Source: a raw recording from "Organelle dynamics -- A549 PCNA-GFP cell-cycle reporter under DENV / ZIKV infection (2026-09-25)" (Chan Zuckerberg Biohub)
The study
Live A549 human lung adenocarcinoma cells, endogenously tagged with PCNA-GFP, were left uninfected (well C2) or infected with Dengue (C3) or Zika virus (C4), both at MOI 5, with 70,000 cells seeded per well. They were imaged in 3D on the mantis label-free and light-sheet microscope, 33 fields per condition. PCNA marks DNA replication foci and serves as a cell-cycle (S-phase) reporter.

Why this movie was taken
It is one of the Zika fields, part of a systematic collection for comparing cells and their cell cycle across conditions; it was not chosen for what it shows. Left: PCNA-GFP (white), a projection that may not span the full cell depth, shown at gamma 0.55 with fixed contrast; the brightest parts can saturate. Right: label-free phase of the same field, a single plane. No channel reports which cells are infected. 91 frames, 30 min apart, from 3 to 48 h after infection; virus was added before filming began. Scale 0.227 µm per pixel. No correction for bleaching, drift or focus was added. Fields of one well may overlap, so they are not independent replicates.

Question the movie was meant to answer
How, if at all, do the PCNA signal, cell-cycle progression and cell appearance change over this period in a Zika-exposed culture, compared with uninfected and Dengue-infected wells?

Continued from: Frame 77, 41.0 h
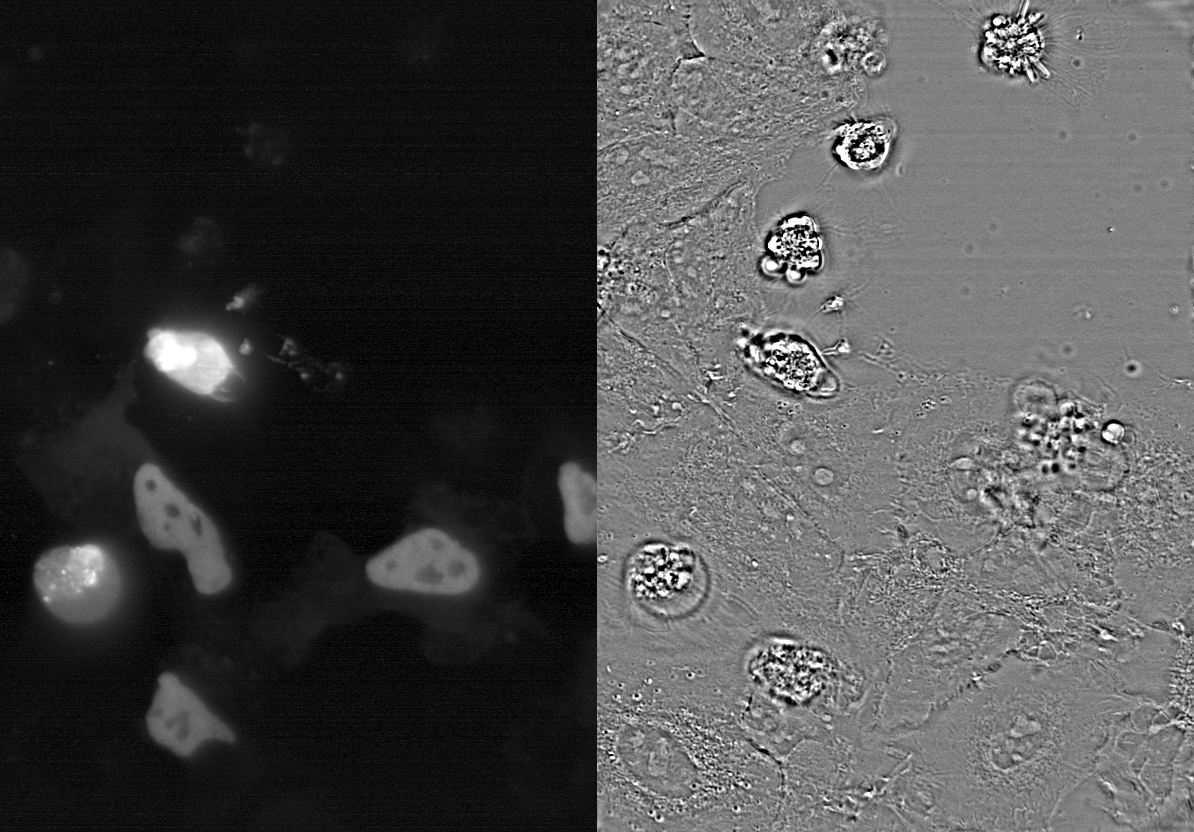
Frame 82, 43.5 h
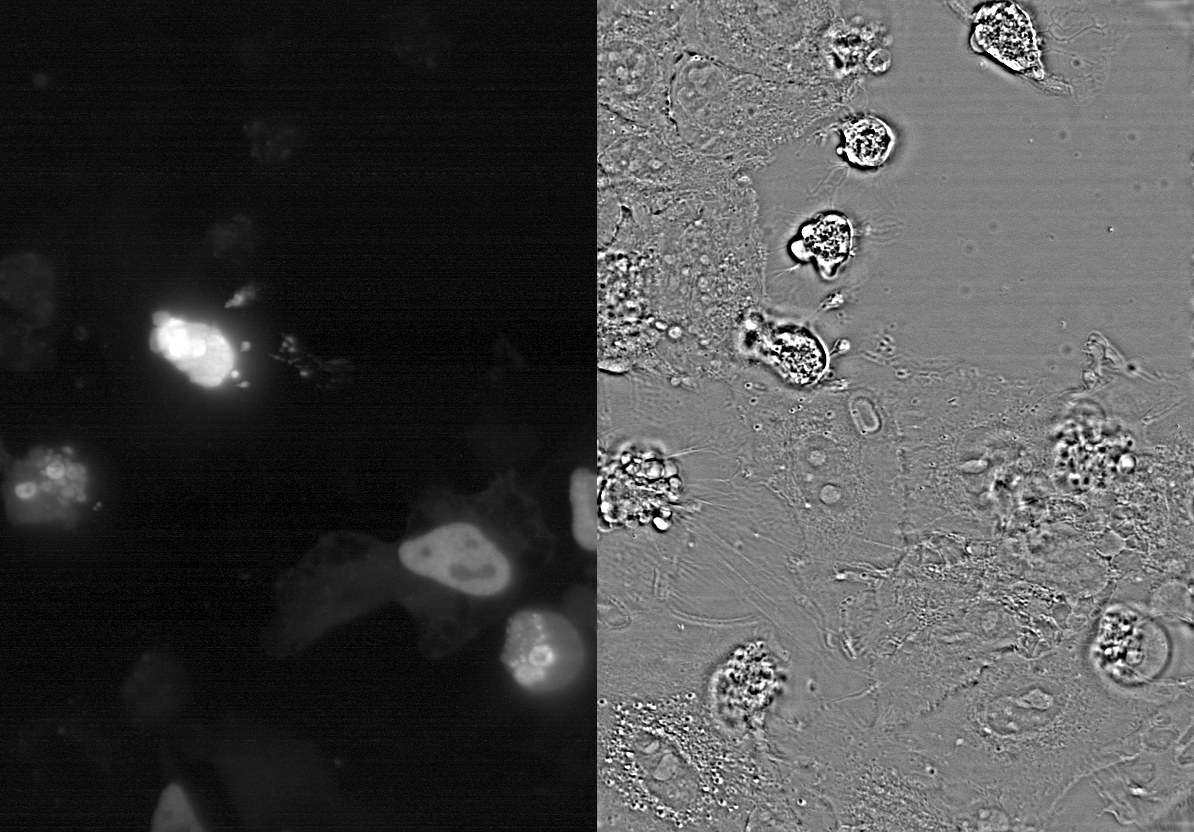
One of the attached labelled cells, the upper of the newest daughters, begins to die without a visible second S phase. Its nucleus stays smooth and without foci through 42.5 h, about 20 h after division. By 43.0 h it has broken into PCNA-filled lumps and blebs while the cytoplasm contracts, and by 43.5 h a vesiculated body lies at the left edge, with retraction fibres where the cell was spread. This speed and fragmentation favour apoptosis, so its foci-free state ended in death rather than stable arrest. The lower-left labelled nucleus, also without foci about 28 h after its division, shifts to the lower border by 43.5 h, nearly out of view.

The PCNA-bright round body travels across the field without spreading, confirming that it is detached; its ring-like clumps resemble those of the newly dying cell. It overlaps that cell just before collapse, but a causal link is unsupported. The top free-margin cell has not respread after 3 h, supporting death, and another granular body grows at the left edge.

Yet an upper-sheet cell is smoothly raised at 42.0 h and flat by 42.5 h, probably dividing. Uninfected sheets under the same illumination are intact and nearly confluent by now, so light stress alone is unlikely to explain these deaths, though infection of the dying cells is still unproven.

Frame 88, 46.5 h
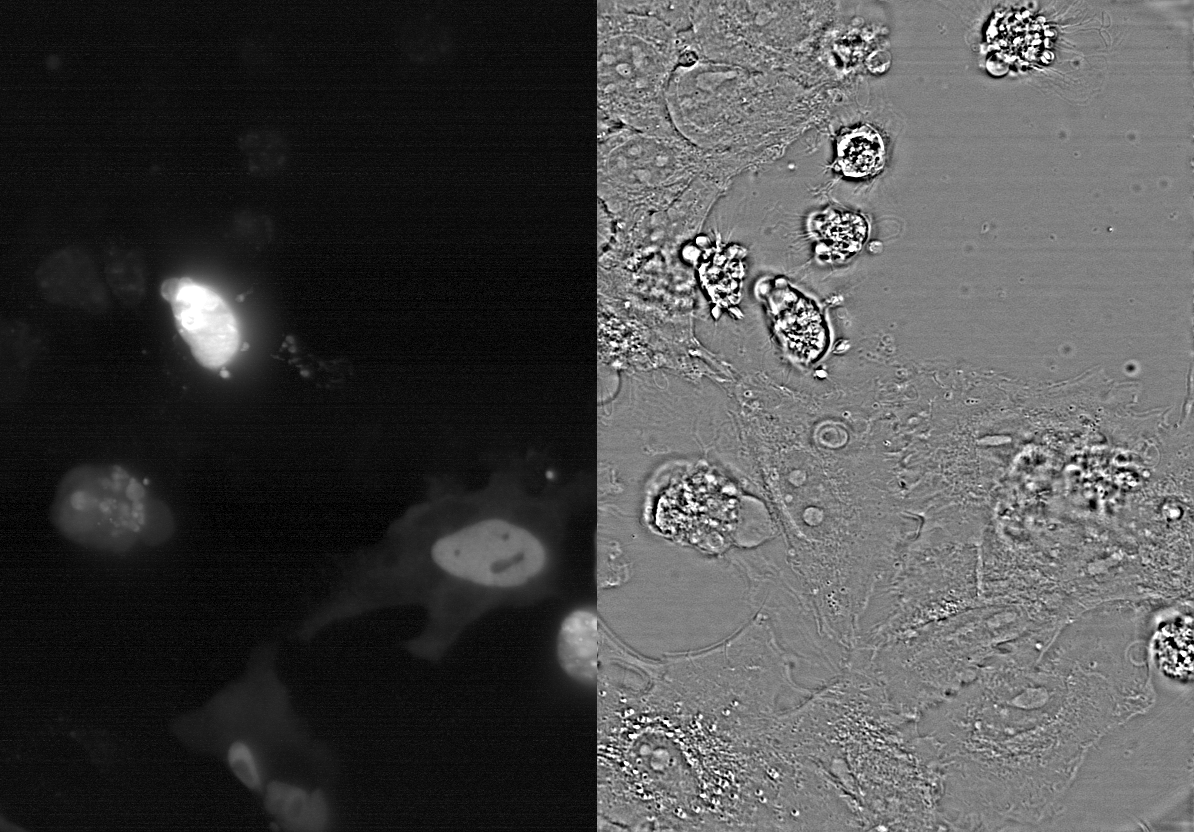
Death spreads inland from the free margin. A previously flat, unlabelled cell at the sheet's edge, beside the dead uppermost cell, blebs vigorously by 45.0 h and condenses into a granular body by 46.0 h. The sheet border recedes around it. Speed and blebbing favour apoptosis, but it has had little time to respread. The top free-margin cell remains rounded after 6 h, confirming its death.

The labelled cell that collapsed at 43.0 h swells into a rounded body by 44.5 h and then grows a blister by 46.5 h. Dim, diffuse PCNA fills the blister, so its membrane probably still retains protein while volume control fails, an approach to secondary necrosis.

The surviving central labelled nucleus, the lower of the newest daughters, stays smooth with dark nucleoli about 24 h after division, while its cell retracts a long process. Near the lower border, an attached labelled cell enters with two nuclear bodies, one blotchy; a folded, fragmented or double nucleus is possible, so I cannot stage it. No clear mitosis is visible, and infection remains unidentified.

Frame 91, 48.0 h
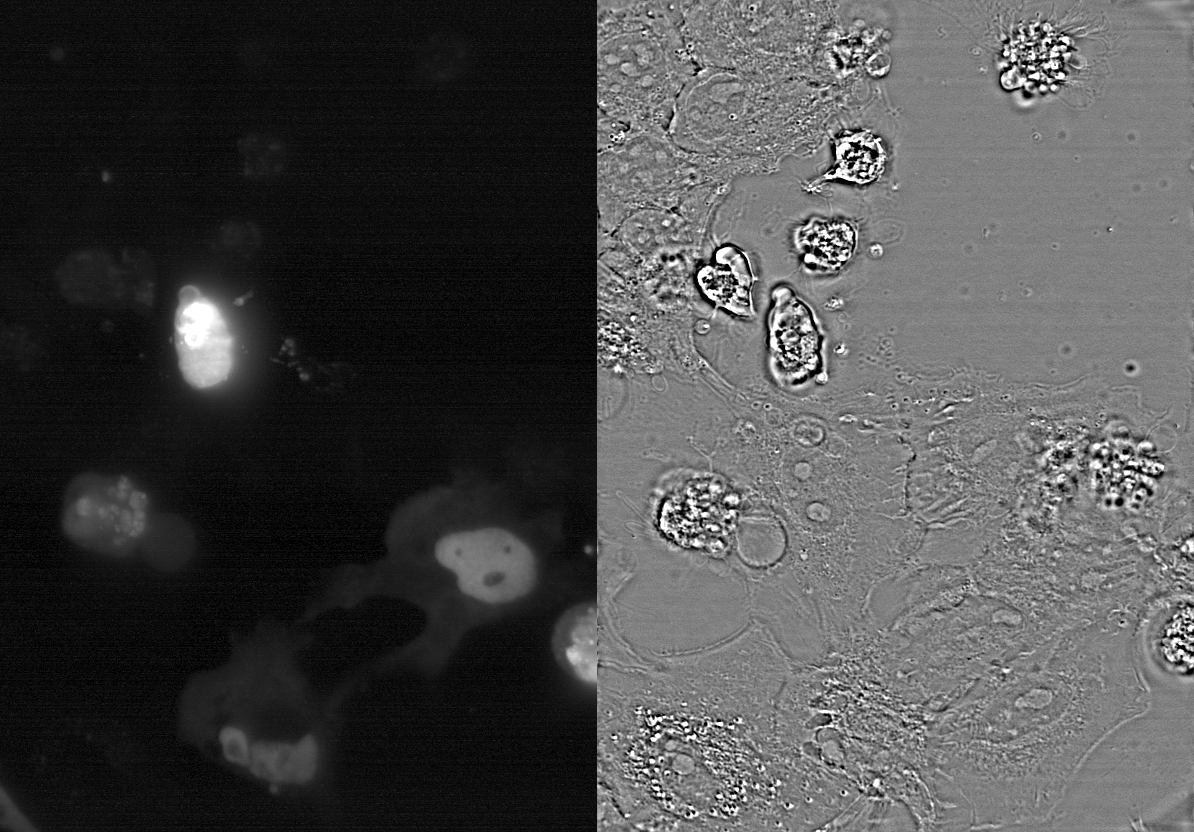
The dead cells move further into late breakdown, while the surviving labelled cells still show no sign of restarting replication. The blister on the labelled cell that collapsed at 43.0 h rounds into a thin-walled sphere by 47.0 h and stays filled with dim PCNA to 48.0 h, so its membrane probably still holds some protein. The former uppermost cell remains PCNA-bright 13.5 h after contracting. The sheet-edge cell that blebbed at 45.0 h has not respread after 3 h, supporting death.

The central labelled nucleus becomes notched and its elongated nucleolus more compact, but its PCNA stays smooth, about 26 h after division. The lower labelled cell spreads and remains attached; its two nuclear bodies stay unstageable.

No clear mitosis appears. This field thus goes from active cycling to foci-free labelled nuclei and recurrent death. Uninfected fields filmed alike end as intact, nearly confluent sheets without such corpses, and a second Zika field also fills with them, so the deaths track exposure to the virus, although no stain shows which cells were infected.

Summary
A549 cells load PCNA onto DNA as foci during S phase and release it into a smooth nuclear pool when replication ends. At mitosis that pool mixes with cytoplasm, and the daughters re-import it. Early on, the labelled minority cycled asynchronously. Three labelled cells went from S phase to mitosis, at 7.5, 15.0 and 21.5 h, each after about 1.5-2 h in G2. The central cell replicated from about 6.5 to 20.0 h. A fourth labelled cell, at the corner, divided at about 13 h. After about 20.5 h no attached labelled nucleus showed clear replication foci, although unlabelled cells probably divided until about 42 h. Death began with an unlabelled cell at 25.5-26.0 h and became recurrent from 29.5 h. The uppermost labelled cell contracted at 34.5 h, free-margin cells by 36.0 h, a mid-sheet cell probably by 36.5 h, and the upper of the newest labelled daughters at 43.0 h. Most died by abrupt contraction and blebbing, favouring apoptosis, and some later grew blisters. A thinned but attached sheet remained at 48 h.

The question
Early cell-cycle progression looks normal. The 13.5 h S phase and 1.5-2 h G2 fall close to uninfected cells (S phase roughly 11-15 h), so there was no early, general block. The late period differs. Three uninfected fields, filmed alike, closed into nearly confluent sheets without persistent collapsed cells, while this field, a second Zika field and a Dengue field filled with granular corpses; in the Dengue field they were present by 15 h. Light stress or crowding alone therefore explains the deaths poorly. The labelled cells' failure to restart replication is weaker evidence: eight daughters in two uninfected fields restarted 4-10 h after division, but a pair in the third stayed foci-free for over 30 h. Fields within a well are not independent replicates, few labelled cells were followed, and infection was not reported. In other work wild-type A549 cells survived low-dose Zika unless RIG-I was deleted, when they shrank and blebbed in apoptosis (PMC7349056), so dose and innate response may decide the outcome.

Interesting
1. No labelled daughter was seen restarting replication: the lower newest daughter was followed for 26 h, the lower-left one for about 28 h, and an older one, clipped by the field's edge, for about 36 h. This may be prolonged G1 or quiescence; A549 cells have wild-type p53 and can enter p21-dependent quiescence (PMC11876327). The absence of foci is fairly certain, a viral cause much less so. Compare intermitotic times across all fields, add a CDK2 or p21 reporter and stain for viral antigen.

2. The uppermost cell, with the largest nucleus and very strong PCNA, lost its weak puncta by about 9-10 h, stayed smooth for about 24 h without dividing, and then died. Neighbours divided within 2 h of losing foci, so a G2-like arrest or polyploidy is plausible, though the weak puncta may not have been replication. Measure DNA content, cyclin B1 and γH2AX in similar cells.

3. Many deaths lay along the free margin, but several occurred inside the sheet. One margin cell stayed raised and granular for about 9 h before collapsing at 32.5 h, unlike the abrupt others, so there may be more than one route to death. Map caspase-3 and viral antigen against distance from edges in all wells.

